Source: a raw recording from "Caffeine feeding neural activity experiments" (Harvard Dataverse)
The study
Five starved, tethered adult female Drosophila with GCaMP6f (calcium) and tdTomato (anatomy) in all neurons were imaged in 4-min trials before, during and after drinking sucrose alone (one fly) or with 8 (one) or 40 mg/ml caffeine (three). Controls are pre-feeding trials and the sucrose-only fly; trials of one fly are repeated measures.

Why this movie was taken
Feeding trial of high-caffeine fly 1, starved 21-23 h. The ball is lowered and a glass needle offers 40 mg/ml caffeine + 8 mg/ml sucrose; ingestion times are not logged. Top left: two-photon cross-section of the cervical connective, dorsal up (inferred), green GCaMP6f, magenta tdTomato, not motion-corrected; axons appear as ellipses, paired giant fibres lie at the dorsal midline. Top right: motion-corrected GCaMP dF/F, black 0 or less, blue 40%, red 100%, orange 200%, yellow 300%, white 400% or more; F0 from this trial's dim frames; residual motion can mimic signal, mainly at edges. Bottom: synchronised side view, head right, time-averaged, so moving legs blur. 243 frames, 0.986 s each, 0-239.5 s; 0.48 µm/px across, about 0.5 vertically (inferred). Not selected for content; may be uneventful.

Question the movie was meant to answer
Does calcium activity in the connective change during the feeding trial, where and when, and how does it relate to the fly's visible behaviour?

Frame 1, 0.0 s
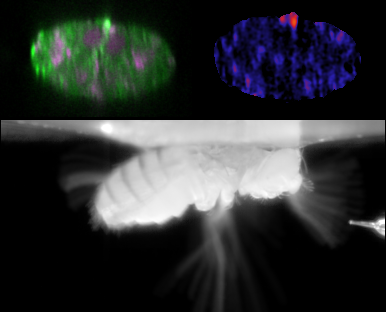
The cervical connective is the fly's neck cable: descending axons carry the brain's commands to the leg, wing and abdominal circuits of the ventral nerve cord, and ascending axons report back on movement and body state. GCaMP6f brightens when spiking raises calcium in these axons, while tdTomato marks their anatomy. The trial offers a hungry fly sugar mixed with caffeine. Sugar should promote feeding, whereas caffeine tastes bitter to flies. Once absorbed, it can keep flies awake by raising dopamine signalling, an effect that in flies does not need the one known adenosine receptor [PMC4751479].

At the start, the fly is active and apparently not drinking. Its legs sweep through the air as blurred fans, the needle tip lies ahead of and below the head, and no extended proboscis reaches it. Most of the connective sits near its baseline, with only scattered weak dF/F, so this leg movement is not accompanied by broad, strong activation. The two giant fibres, large escape axons, are dominated by tdTomato and show little calcium rise. The exception is the dorsal midline just above them: one spot at roughly 130-160% dF/F, also bright in raw GCaMP, with a weaker neighbour beside it. They may be active axons or small bundles, but their edge position leaves residual motion possible. The abdomen, with its segments visible, gives a reference for any later swelling from a meal.

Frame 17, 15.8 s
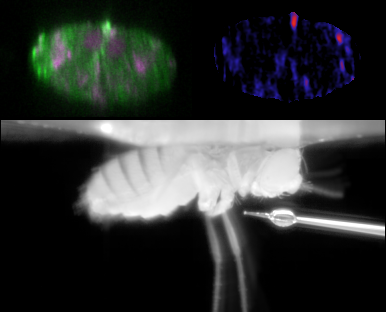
A small group of dorsal axons fires strongly as the fly stops flailing, then the fly briefly puts out its proboscis. From 4.0 to 7.9 s the legs are held still and most of the connective falls close to baseline. In contrast, two spots flanking the earlier midline spot flare, one reaching 400% dF/F and the other about 270%, while the earlier spot between them nearly falls silent. Raw GCaMP brightens several-fold, far more than tdTomato, arguing against motion. There are thus at least three dorsal axons or bundles here: a central one active during sweeping, and a flanking pair active in this pause. A spot near each lateral edge rises and falls with the pair, peaking at 5.9 s.

The flare begins before the needle reaches the legs or head, so contact with caffeine or sugar did not start it. At 6.9 s, as the needle passes the forelegs, a rounded lobe drops from under the head for about a second: probably a proboscis extension that reaches no food. The flare starts about 3 s earlier, so these axons could prepare or accompany a feeding attempt, or signal the pause itself; their direction is unknown. It fades from 8.9 s as sweeping resumes, and the central spot recovers to about 130-140%. By 15.8 s the middle legs are quieter again without a second flare, so quiet legs alone do not explain it. The needle now lies beneath the head, untouched.

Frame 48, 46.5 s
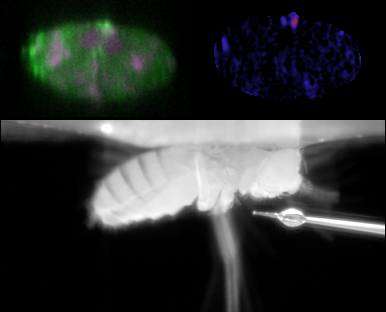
The fly alternates sweeping with short pauses in which it probes with its proboscis, and the flanking dorsal axons flare again. The forelegs sweep ahead of the head and, at times, the hind legs beat above the abdomen. At 34.6, 38.6 and 43.5 s the legs largely stop and an opaque lobe hangs beneath the head toward the needle, probably an extended proboscis. It does not reach the liquid, and the abdomen shows no swelling.

The flanking pair, with the same two lateral-edge spots, reaches about 140-175% dF/F at 22.8-23.8 s and more than 350% on its stronger side at 43.5 s. The second flare coincides with a probe and a pause. The first comes during sweeping with no visible lobe, and the probe at 34.6 s brings almost no rise, so the link is loose. In other work, some ascending neurons report proboscis extension to the brain [PMC10076225]; these axons might be of that kind, or might carry a command for pausing or feeding.

The central midline axon instead stays near 100% through much of the sweeping and drops to 15-25% in the pauses at 34.6 and 38.6 s. It is also nearly silent at 41.6 s while the forelegs sweep, so movement does not fully explain it. A weaker ventral spot beside the midline at 31.7-36.6 s could be a small active pathway. No food has been taken, so none of this is a caffeine effect.

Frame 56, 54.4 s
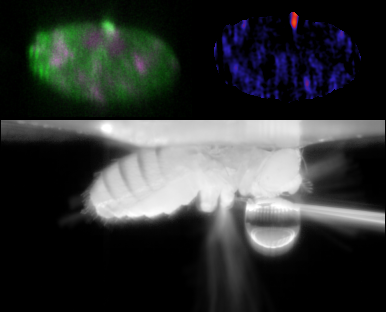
The fly pauses, resumes sweeping and then meets the food. At 48.5 s every visible leg is held still without a visible proboscis probe, and the central midline axon and its flanking pair are all silent, so a pause alone does not set off the flanking flare. A large drop swells from the needle at 49.5 s, hangs below the head, and is raised to the mouthparts at 54.4 s. Contact is likely but drinking is not shown, since no extended proboscis is visible, the drop has not clearly shrunk and the abdomen has not enlarged. The forelegs keep sweeping, the hind legs beat behind the abdomen at 53.4-54.4 s, and the abdominal tip rises.

The central midline axon returns with the sweeping, reaching about 150% dF/F at 50.5-51.5 s. It falls to about 35-60% at 53.4 s amid continued movement and recovers to about 150% at 54.4 s, while the stronger flanking axon stays silent. The first rise precedes mouthpart contact and fades with the drop still there, so neither tasting by mouth nor the drop's presence explains it; movement or arousal fits better. Paired ventral spots at 51.5 s may be bilateral motor or sensory pathways, but the streaky, widespread rise at 54.4 s accompanies tissue distortion and could be motion. Any action of absorbed caffeine would be premature here.

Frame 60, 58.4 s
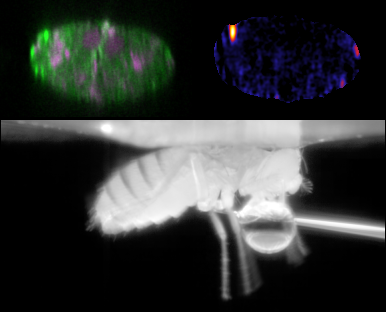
The connective switches pathways as the fly settles onto the food. Through 56.4 s the forelegs and middle legs still sweep, and the central midline axon or bundle holds near 200% dF/F. At 57.4 s the sweeping eases and this signal drops to a trace, while a dorsolateral spot on one side lights up and exceeds 300% by 58.4 s. Two weaker spots appear on the opposite flank.

By 58.4 s one leg hangs still, the others move less, and the abdomen tilts downward. A bridge joins the underside of the head to the lowered drop. It is probably an extended proboscis, but a film of liquid could look similar, and the drop has not clearly shrunk.

The dorsolateral axons may carry a feeding-related command or postural feedback. The rise is probably genuine, since raw GCaMP climbs there several-fold, well beyond the change in tdTomato. This axon lies about 5 µm from the edge spot on the same side that flared with the earlier pauses, and that older spot stays dim, so settling on food recruits a different fibre. The upper spot on the opposite flank does match a site active in those pauses. The flanking midline pair is still silent, so quieting alone does not trigger it.

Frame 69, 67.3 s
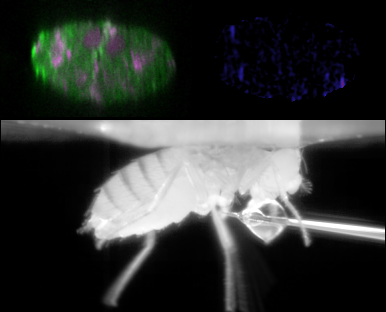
The fly is now drinking. Beneath the still-attached mouthparts the drop shrinks from a full sphere to a pointed drop about four-fifths as wide by 67.3 s, far too fast for evaporation. Over the same seconds the abdomen's side-view area grows by about 12%, its segments spreading apart. Liquid is therefore very probably entering the crop or gut rather than only being drawn back into the needle, and the bridge is best read as an extended proboscis.

Most leg movement stops from 59.4 to 64.3 s. The dorsolateral axon or bundle stays near 300-330% dF/F through 63.3 s, starts to fall at 64.3 s while the legs are still quiet, and is almost silent at 67.3 s, when a hind leg has swung down and another leg is sweeping. Raw GCaMP fades too. Because it fades while the drop keeps shrinking and before the legs move, it follows neither intake nor still posture closely; it may mark the settling onto food.

A dorsal-midline pair flanking the central axon flares at 60.4-62.3 s, together with a spot on the opposite lateral edge, and is nearly gone by 65.3 s. One member lies slightly nearer the midline than in the earlier flares, so it may be a neighbouring fibre. As before, the flare comes as the legs stop and the proboscis is out, but drinking continues without it. No broad, caffeine-like activation appears.

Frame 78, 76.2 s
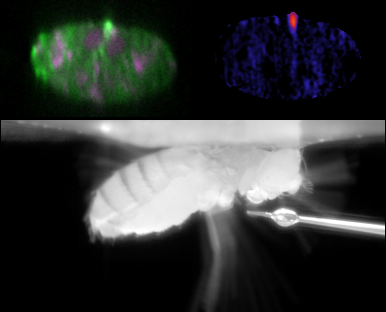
The fly drinks while largely holding still, then returns to leg sweeping once the food is pulled away. The drop, still sizeable at 67.3 s, shrinks to a thin bead on the needle by 71.3 s while an opaque bridge stays attached and tapers toward it, supporting an extended proboscis. The abdomen swells in step: by 72-73 s its side-view area is about 17% larger than at 58.4 s, so the missing liquid has largely been swallowed. By 73.2 s contact has broken, leaving a rounded bulb under the head, probably the retracting proboscis or clinging liquid. The legs remain still at that moment, so stillness briefly outlasts feeding contact.

From 70.3 to 73.2 s nearly the whole connective is quiet, including the dorsolateral pathway and the flanking midline pair, so sustained drinking needs neither: both may mark the onset of settling or feeding.

When sweeping resumes by 75.2 s, the central midline axon or bundle rises to about 100-150% dF/F, as it did more weakly at 69.3 s with foreleg movement. Here it accompanies movement, perhaps as arousal or renewed searching. The weak, widespread rise may be locomotor activity, but tissue motion is equally plausible. No caffeine action is evident, only seconds after the first intake.

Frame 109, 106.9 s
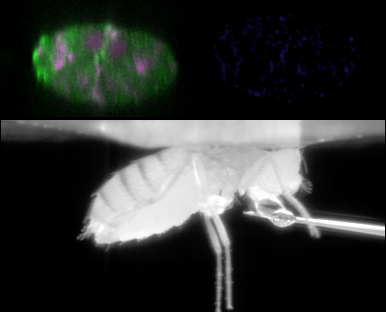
The fly alternates between leg sweeping and complete stillness, and the central midline axon follows that switch better than it follows contact with food. It is silent at 81.2 s, with liquid bridging head and needle and most legs still. It reaches about 125% dF/F at 86.1 s, when contact is broken and a foreleg sweeps, falls silent in the pause at 88-89 s, and stays active, at about 60-160%, at 91.0-97.0 s as the legs flail despite renewed contact. By 101.9-106.9 s contact persists, but every visible leg is still and almost the whole connective is silent. This favours a movement or arousal signal.

The flanking midline pair and the dorsolateral pathway stay silent or nearly so in these pauses, although liquid touches the mouthparts, so neither is a simple signal of stillness or contact. A flank spot at 91.0 s may be edge motion.

The bridge now looks like a transparent liquid column with an opaque bulb, probably the proboscis, dipping into its top. The abdomen keeps the size it gained in the first meal, about a sixth larger than before, and hardly changes until about 104 s, so little is swallowed during the sweeping bouts. It starts to grow again as the fly holds still with the liquid. No sustained caffeine-like activation appears.

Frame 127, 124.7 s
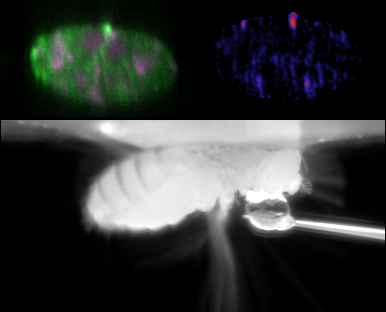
The fly drinks through a long stillness, then resumes vigorous leg movement, and its connective wakes with it. From about 99 to 117 s the legs hold one posture with liquid at the mouthparts. From about 104 s the abdomen swells steadily, by roughly 6% in side-view area, although the liquid also enlarges, so fluid is being supplied faster than it is swallowed. The axons stay almost silent throughout, apart from a faint flanking-midline trace at 109.9-110.8 s: swallowing for many seconds needs no strong activity in this cross-section.

By 118.8 s the legs sweep, and the central dorsal-midline axon or bundle reaches about 115-155% dF/F, brightening in raw GCaMP too. It remains active through 124.7 s, strengthening its link to movement or arousal; at this sampling, which starts first is unresolved.

Weaker activity then spreads as movement continues and the abdominal tip rises. A ventral spot on one side of the midline leads from 119.8 s and its counterpart joins by 124.7 s; together they resemble the pair at 51.5 s, so they may be leg or abdominal pathways on the two sides, though tissue motion could contribute. The dorsolateral edge spot is less secure.

The liquid stays attached to the head in both states, so contact alone does not drive these axons. Strong, widespread activation suggesting a caffeine effect is still absent.

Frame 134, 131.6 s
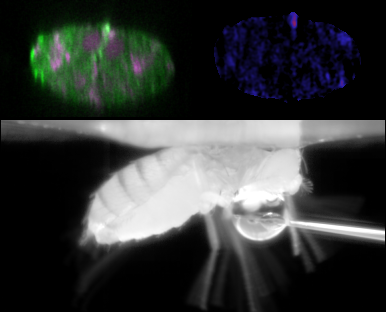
The fly briefly pauses its leg movements and then restarts them, and the central dorsal-midline axon or bundle follows closely. It reaches roughly 100-115% dF/F at 126.7 s amid sweeping and falls to a weak trace at 128.7-129.6 s, when the legs nearly stop and their segments become distinct. As sweeping resumes at 130.6 s it recovers to about 95%, then is weaker at 131.6 s while some legs hold steadier. This repeat on a seconds scale strengthens its link to movement or arousal, though a dip at 125.7 s amid continuing leg motion shows the coupling is loose. It could be a descending drive or ascending feedback; frames about a second apart cannot separate them.

The paired ventral spots fade by 128.7 s and recover only weakly as sweeping restarts. They were present in earlier sweeping bouts, so they probably relate to leg movement, but to some actions more than others, or depend partly on tissue motion. A dorsolateral edge spot at 125.7-126.7 s is equally brief and may be residual motion.

Liquid stays attached to the head throughout, and its lower part becomes a rounder, hanging drop, so contact alone does not explain the switch. The abdomen tilts down and keeps its enlarged size without clearly growing during these few seconds.

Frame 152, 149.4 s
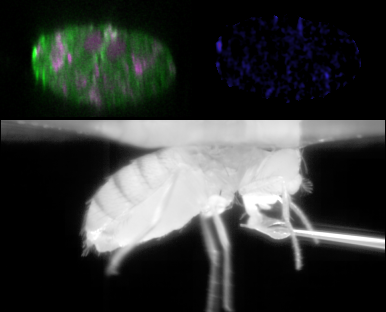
The fly pauses, restarts and pauses again while taking a second large meal, and the central dorsal-midline axon or bundle largely tracks the switches in movement. It falls silent by 134.6 s as the legs settle, and at 137.6 s, with every visible leg still, nearly the whole connective is quiet. When sweeping returns it reaches about 190-210% dF/F at 140.5-141.5 s and brightens in raw GCaMP. It decays to a trace at 144.5 s while the legs still sweep, and a further bout at 146.5 s brings no recovery, so it may mark movement onset or arousal more than ongoing leg motion.

The drop, large until 140.5 s, shrinks steadily to a small remnant by 149.4 s, exposing an opaque structure that reaches from the head into the liquid, probably the extended proboscis. Over the same seconds the abdomen's side-view area grows by about 7%, so the fly is swallowing and withdrawal into the needle cannot be the main explanation. Intake begins during sweeping and continues as the midline signal fades, so this signal does not simply report drinking; nor does the dorsolateral pathway of the first meal return. The weak lateral-edge spot at 149.4 s may be motion; no broad caffeine-like activation appears.

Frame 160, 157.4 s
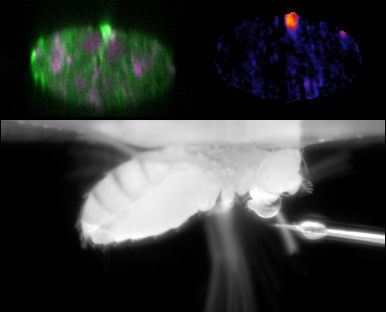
The fly finishes its meal, stops holding still and starts vigorous movement, and dorsal-midline axons are strongly recruited. Through 154.4 s the legs make only small adjustments, including hind-leg and middle-leg shifts at 150.4-152.4 s, while the midline shows at most a weak trace. By 156.4 s the legs sweep widely and the central axon or bundle reaches about 110-140% dF/F, rising to about 200% at 157.4 s. Raw GCaMP brightens too, and the active patch widens toward one side, so a flanking fibre probably joins it. Small leg shifts are therefore not enough; the central pathway more likely reports vigorous movement or arousal, but its direction and which begins first remain unresolved.

The abdomen reaches its largest size by about 152 s, roughly a third more side-view area than before the first drop, and then stops growing: intake has ended. The earlier shrinkage of the drop was therefore mostly swallowed.

At 156.4 s the mouthparts still appear close to the needle, which is blurred by motion, so disturbance of the food could have prompted the struggle; satiety is another possibility. Contact has clearly broken by 157.4 s, with a drop clinging beneath the head and a bead on the needle. The clinging liquid is probably uneaten, newly supplied or regurgitated. The weak ventral and lateral-edge spots may partly reflect motion.

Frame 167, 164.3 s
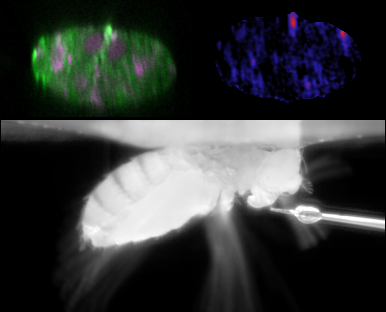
The fly keeps struggling, but its dorsal-midline axon or bundle settles from a strong burst to a lower level. It holds near 200-300% dF/F through 158.3 s, then weakens to about 100-200% by 160.3 s and stays there as the legs sweep, with raw GCaMP dimming in parallel. Hind-leg beating joins in at 163.3-164.3 s without a second flare, so this pathway does not scale with how many legs move. An onset or arousal burst followed by weaker sustained firing fits best, since GCaMP6f would probably fade further over these seconds if spiking had stopped.

The needle tip is brought back to the clinging drop by 159.3 s, with no matching rise, so renewed food contact does not drive these axons. The drop persists at 162.3 s, blurs at 163.3 s and is gone by 164.3 s. That loss is probably too abrupt for swallowing alone; dislodging by a foreleg or withdrawal into the needle is plausible. The intermittent dorsolateral edge spot remains suspect for motion, and no broad caffeine-like activation appears.

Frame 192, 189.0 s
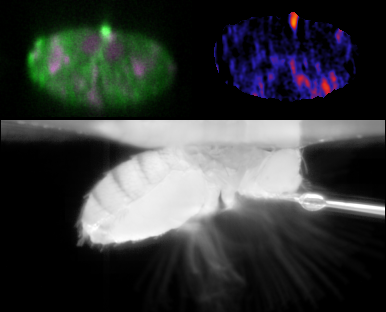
The fly stops, restarts and ends in a vigorous struggle against the needle, while its connective shifts from near-silence to its broadest activity in this part of the trial. At 176.2 s, with the needle withdrawn and every visible leg still, nearly all axons are quiet, so stillness and silence coincide without food contact too. The abdomen keeps its swollen size, so no further meal has been taken. When the forelegs resume sweeping, the central midline axon or bundle recovers, at about 100-160% dF/F by 180.1-181.1 s, while the rest stays dim. By 185.1 s more legs beat hard and weak activity spreads, yet the midline signal has fallen to about 60%, again showing that it does not scale with leg vigour.

The midline signal climbs again from 186.1 s, before the needle reaches the mouthparts, and peaks at about 200% as it arrives at 189.0 s. Arousal or the harder struggle could drive it; touch can at most add to it. One-sided ventral patches near 100-150% could be leg pathways. The connective blurs at this moment, but raw GCaMP roughly doubles there while tdTomato barely changes, so genuine activity is likely. The bulb beneath the head flattens before contact, suggesting proboscis retraction. No drinking or caffeine effect is evident.

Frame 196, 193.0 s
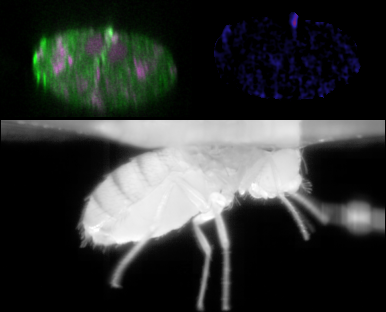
The fly comes out of its struggle into stillness as the needle is withdrawn, and its connective quiets in stages. At 190.0 s the leg beating eases, with a foreleg folded under the head, while the central midline axon or bundle falls to roughly 130% dF/F. Vigorous sweeping returns at 191.0 s without a new flare. The midline signal holds near 100-150% at 192.0 s as the legs slow, then drops to a weak trace at 193.0 s, when the visible legs hang still. Lingering GCaMP6f calcium could explain part of this lag, so spiking may have stopped earlier.

The one-sided ventral patches shrink in place from 189.0 to 191.0 s and have almost gone by 192.0 s. Their gradual fade after the tissue sharpens supports genuine activity, perhaps a brief leg or touch-related response, though some motion remains possible.

The needle's bead persists through 192.0 s, no extended proboscis is clear and the abdomen does not grow, so drinking is not shown. The quieting argues against sustained, broad caffeine-like activation here.

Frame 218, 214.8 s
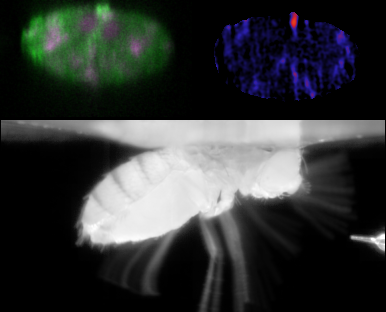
The fly goes from rest to a sustained struggle with the needle well away from its mouth, so neither food contact nor drinking drives this bout. At 196.9 s only a hind leg swings while the other legs hang still and nearly all axons are silent: one moving leg is not enough to recruit them. By 199.9 s the legs thrash and the abdomen itself blurs. Weak dF/F spreads over both flanks, but the central midline axon or bundle is only faintly active, at about 50-65%.

It reaches about 170-180% at 201.9-203.9 s and drops to about 30% at 207.8 s while the legs still beat. It stays at 55-70% through a brief lull in the legs at 209.8 s, then returns to about 130-150% at 211.8-214.8 s. This weakens my movement-onset reading: the pathway turns on intermittently within movement, perhaps with bouts of arousal or a particular action. The flanking pair stays silent or weak. The ventral streaks near the midline at 214.8 s coincide with a shifted, blurred connective, so motion is likely. Widespread activity stays weak and varies with the struggle rather than building up, unlike a sustained caffeine effect, and the abdomen keeps its size.

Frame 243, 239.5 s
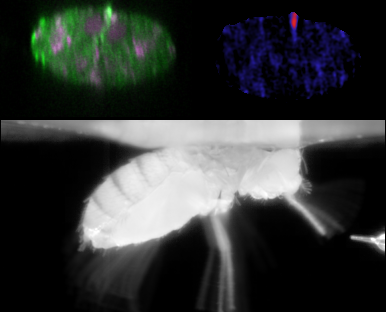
The fly switches from movement to full stillness and back with no food near its mouth, and the central midline axon or bundle follows. As the legs sweep through 218.7 s it fluctuates between about 45 and 150% dF/F. From 221.7 to 226.6 s every visible leg is sharply still and almost the whole connective is silent. At 227.6 s a foreleg leaves a faint image in its resting posture within the blur of new sweeping, so this frame probably catches the restart. The midline signal is then about 45%, reaches 120-150% within the next two seconds and fluctuates to 239.5 s as the legs keep sweeping.

This rise over one to two seconds would fit movement feedback or arousal, but indicator lag and sampling leave a command that leads movement possible. Weak, diffuse dF/F returns too, from locomotor axons or tissue motion. At 234.6 s, just after a lull in the legs, one flanking axon briefly reaches about 100% while the central one dips, a weak echo of the early pause flares and evidence that the two remain separate.

Across this trial, the most consistent calcium change is thus midline activity loosely tied to movement. The abdomen stays about a third larger in side view than before feeding, yet no sustained caffeine-like activation appears, although slower drug effects could emerge later.

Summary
The cervical connective links brain and ventral nerve cord through descending command axons and ascending feedback axons. In this hungry fly most of it stayed near baseline, with activity confined to small pathways. The dorsal midline held at least three: a central axon or bundle active during leg movement, and a pair flanking it. The pair flared at 4-9 s (up to 400% dF/F), 23-24 s, 43.5 s and 60-62 s, mostly as the legs stopped, with brief proboscis extensions at 6.9 and 43.5 s and an extended proboscis at 60-62 s. As the fly settled on the drop, a dorsolateral axon rose at 57.4 s, exceeded 300% by 58.4 s and was nearly silent by 67.3 s.

The fly drank substantially. Drops shrank at about 60-71 s and 140-149 s, and the abdomen's side-view area grew in step: by about 17% by 72 s, a further 6% during stillness at 104-118 s, and to about a third above its starting size by 152 s. It then stayed constant. Posture contributes little to so lasting a change, so a filled crop or gut is likely.

From about 80 s, stillness came with near-silence (101.9-115.8, 137.6, 176.2, 222.7 s), while struggling often recruited the central midline axon, which peaked near 200% at 141.5, 157.4 and 189.0 s.

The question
Partly answered. Calcium activity does change, mainly in the central midline axon or bundle. It averages about 90% dF/F when the legs sweep and 10% when they are still, but the coupling is loose: it fell to about 30% during struggling at 207.8 s and faded at 144.5 s amid sweeping. The flanking pair did the opposite, flaring in several pauses, mostly before and at the first meal. The dorsolateral axon was strongly active only around the first settling and feeding episode.

Neither food contact nor drinking alone predicts the midline signal: the long drinking stillness at 104-118 s was almost silent. No caffeine-like build-up appears: during movement, mean dF/F over the connective is about 10% both before contact (0-49 s) and at the end (200-240 s). Broad activity also needs no caffeine, since in the sucrose fly's unfed trial it reached a mean near 55% during movement, against about 21% at most here. A slower caffeine effect can be neither shown nor excluded. Direction and order of onset remain unresolved at 0.986 s sampling.

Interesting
1. The flanking midline pair often fires when the fly pauses and puts out its proboscis, and is mostly weak after the first meal apart from a flare near 158 s. It could carry a feeding-attempt or pause signal that fades with hunger; ascending neurons that report proboscis extension are known from other work [PMC10076225]. Confidence is high that it differs from the central axon and low for its role: one early flare came during sweeping, and another began about 3 s before the proboscis appeared. Test with sparse driver lines, a close-up mouthpart camera and fed versus starved flies.

2. The dorsolateral pathway brightens at the first settling and fades while the drop still shrinks. It could signal feeding onset or mouthpart touch. Confidence is low: it happened once, near the edge, and did not return in the second meal. Test with repeated offers of water, sugar and bitter caffeine and with volumetric imaging.

3. The fly drinks much of a strongly caffeinated, bitter meal, yet vigorous struggling continues to the end. Hunger may have overridden bitterness; a full meal may not have calmed the fly, or caffeine may have sustained arousal. Confidence is high for enlargement and low for cause. Test with dyed food, measured abdominal volume and sucrose-matched controls over longer recordings.

